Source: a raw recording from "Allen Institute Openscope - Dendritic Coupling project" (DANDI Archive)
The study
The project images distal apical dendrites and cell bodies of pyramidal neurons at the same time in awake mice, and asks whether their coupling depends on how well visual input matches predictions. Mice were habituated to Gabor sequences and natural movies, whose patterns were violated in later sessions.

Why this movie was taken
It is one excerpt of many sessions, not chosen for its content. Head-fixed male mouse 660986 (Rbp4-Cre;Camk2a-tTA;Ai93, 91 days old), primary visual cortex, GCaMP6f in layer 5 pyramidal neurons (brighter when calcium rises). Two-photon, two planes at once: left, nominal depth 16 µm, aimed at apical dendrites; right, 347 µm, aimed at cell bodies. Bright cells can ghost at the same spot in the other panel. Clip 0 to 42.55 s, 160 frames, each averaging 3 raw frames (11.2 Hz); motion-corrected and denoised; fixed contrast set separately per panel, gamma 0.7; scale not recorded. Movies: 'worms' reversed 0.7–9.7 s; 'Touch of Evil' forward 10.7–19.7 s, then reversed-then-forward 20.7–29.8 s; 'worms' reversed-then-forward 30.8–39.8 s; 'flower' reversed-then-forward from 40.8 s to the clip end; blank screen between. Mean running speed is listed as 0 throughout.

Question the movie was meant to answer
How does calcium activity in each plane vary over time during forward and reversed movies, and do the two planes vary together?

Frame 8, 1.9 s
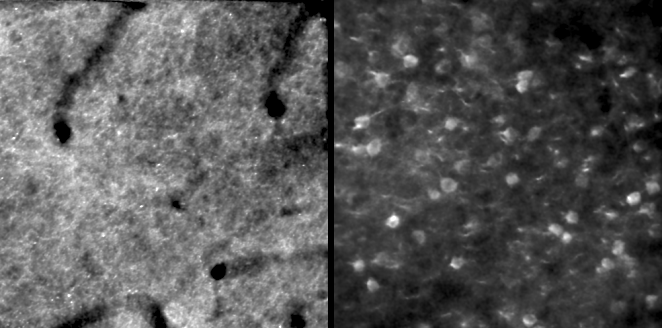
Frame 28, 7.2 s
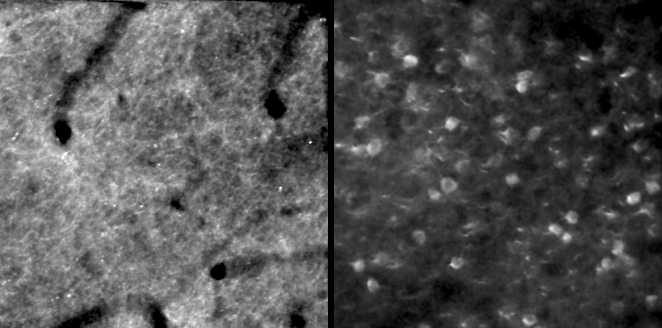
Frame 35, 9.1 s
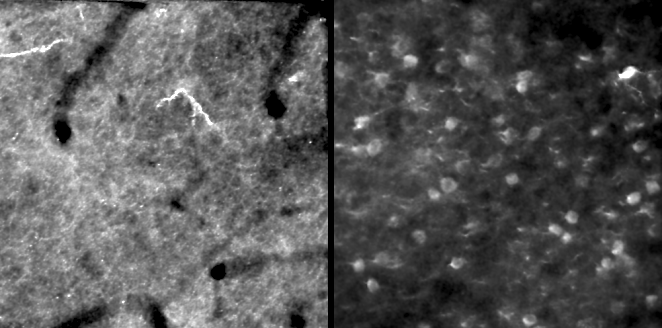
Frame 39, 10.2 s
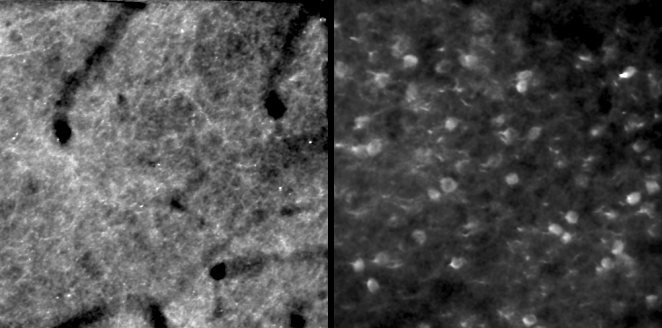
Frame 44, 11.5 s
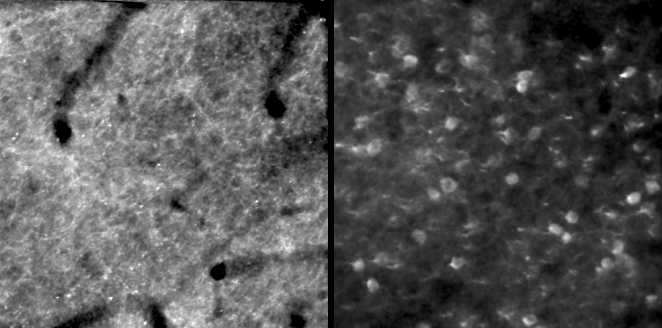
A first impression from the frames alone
One layer 5 soma bursts soon after both 'worms' onsets. Seen: the soma that emerges at 1.6-1.9 s, after the reversed 'worms' onset at 0.7 s, sits at the same position as the soma that flares at 31.0-31.8 s, after the second 'worms' onset at 30.8 s. The notes treat these as separate cells' events. It is nearly invisible at most other shown times. The exception is a short, weaker event at 12.8-13.4 s, about 2 s into forward 'Touch of Evil'. It does not flare in the first 2 s after the 20.7 s onset, nor by the clip end after 'flower' onset. Both 'worms' responses are strong and outlast one sample, and no superficial branch clearly belongs to it. Inference: this may be a cell tuned to the opening of 'worms' or to its onset, and the clearest candidate for repeatable stimulus drive. Latency differs (about 0.9 s, then about 0.2 s), so it may not be locked to one movie frame. The third event also shows it is not exclusive to 'worms'.

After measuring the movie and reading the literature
Same cell fired after both 'worms' movie starts
One deep visual-cortex neuron lit up strongly just after a movie of worms began, both times it was shown, together with a few other cells, perhaps because both showings opened with the same pictures.

The observation holds. One layer 5 soma, dim at rest, brightens strongly after 2 of 2 'worms' onsets. The centroids of its three main events agree to about half a pixel, so this is one cell. It rises at 1.6 s after reversed 'worms' began and at 31.1 s after 'worms' reversed-then-forward began. A smaller event follows the forward 'Touch of Evil' onset, and a weak one that the reader missed occurs at 9.1 s. It is silent soon after the 20.7 and 40.8 s onsets. Its trace in the superficial panel is a ghost at the same spot. Averaging and denoising could blur the timing but not produce the two bursts.

Whether the movie drives this cell cannot be settled here. The needed test, many repeats, is not available. Shifting its trace gives p=0.08, and its 'Touch of Evil' event did not recur when that half apparently replayed. One or two such cells of 106 are expected by chance.

The neighbours are more informative. Seven of 106 somata have events within 3 s of both 'worms' onsets, about two expected; the other five movie pairs share none or one. The excess survives removing the target, but vanishes at strict thresholds. Population similarity of the two openings, target removed, was reached in 0 of 2000 shufflings of cell identity and in 0.45% of arbitrary window pairs, and it survives removal of the population mean, which argues against a generic synchronous onset reaction.

First half of forward 'Touch of Evil' also resembles the second half of its reversed-then-forward version, though that rests largely on three cells. The next day in this mouse, 3 of 4 matched halves were similar and 1 was not. I infer that mixed movies play half the reversed clip, then half the forward clip, so both 'worms' versions share an opening. The record does not say, and I have not seen the frames.

Evidence from other animals is against or absent. The same 'worms' pair showed no similarity in mouse 621603. In mouse 644972 only 1 of 4 identical forward halves did, so power is low. Circular-shift scores used first were too generous, since unmatched movies in other mice reached similar values; I rely on the later tests.

Shared cells fired earlier on the second showing in 7 of 7 cases at one threshold but 12 of 16 at another, and the population lag is within one frame. I do not claim anticipation.

Sparse, well-timed, variable episodes during natural movies are established for mouse V1. No source paper was found. This is probably an ordinary example; the claim goes no wider than this clip.

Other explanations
1. Chance coincidence in an intermittently active cell: single-cell p=0.08; 1-2 such cells expected among 106, and the reader picked the most striking. Not excluded; about 30%.
2. Onset or arousal burst: running 0; the other 5 movie pairs share 0-1 cells; removing the population mean changes nothing (r 0.233 to 0.239). Pupil and eye position unavailable, so a state peculiar to the two 'worms' onsets is untested. About 8%.
3. Two cells at one spot: centroids agree within about 0.5 px. Below 3%.
4. Crosstalk, motion, splice, denoising or averaging: below 2% for the bursts. The soma is much stronger in the deep panel; the left is the ghost. Averaging 3 raw frames and the authors' denoising can blur latency but not create two bursts 29 s apart.
5. Cell exclusive to 'worms': contradicted by the 13.1 s event.

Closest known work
Nearest: PMC8397750 (opened, passages): mouse V1 excitatory cells answer repeated natural clips in sparse, well-timed episodes with variable gain. Same phenomenon; differs in many repeats over weeks and no reversed halves in the passages read. What is left as new: only a single layer 5 example with a half-reversed movie.
PMC8397766 (opened, passages): V1 responses to 30 repeats of 'Touch of Evil', with trial variability and drift.
PMC10619982 (opened, passages): 97% of V1 broad-spiking units movie-tuned, also when immobile; electrophysiology, scrambled control.
PMC6974354 (opened, passages): layer 5 soma-tuft coupling; relevant only to the missing branch.
PMC10860604 (opened, passages): layer 5 somata and dendrites under pattern violation with Gabors.

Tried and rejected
- Soma on days 79 and 92: local registration r=0.91 and 0.81. Faint soma-like spot on day 79, unclear on day 92; no comparable event in Gabors or forward 'worms', only a small rise (about 6 gray levels) at frames 7-8 of day 92. Contrast and running differ, so not a clean absence.
- Palindrome layout of the mixed movie: no target event near 38-39.5 s; worms-R first half vs time-reversed worms-RF second half z -1.1.
- Circular-shift z scores as evidence: unmatched pairs in other mice also reached z 3.8-4.7 (e.g. 'Touch of Evil' R vs 'flower' R, z 4.7), so these z values overstate significance; replaced by the cell-identity and arbitrary-window tests.
- Day 92 matched halves: 0.9%, 6.0%, 2.5% and 21% of arbitrary windows are as similar at lag 0; the last pair (tRF first vs tFR second) is a failure. The largest value (r=0.35) was chosen by scanning lag.
- Positive control in 644972: identical forward 'worms' halves r=-0.10 and -0.10; 'flower' 0.04 and 0.19 (0.04 without the top three cells). So nulls in other mice carry little power.
- Superficial branch: shared left-panel peaks (robust z up to 7.6) are scattered points or ghosts of deep somata.

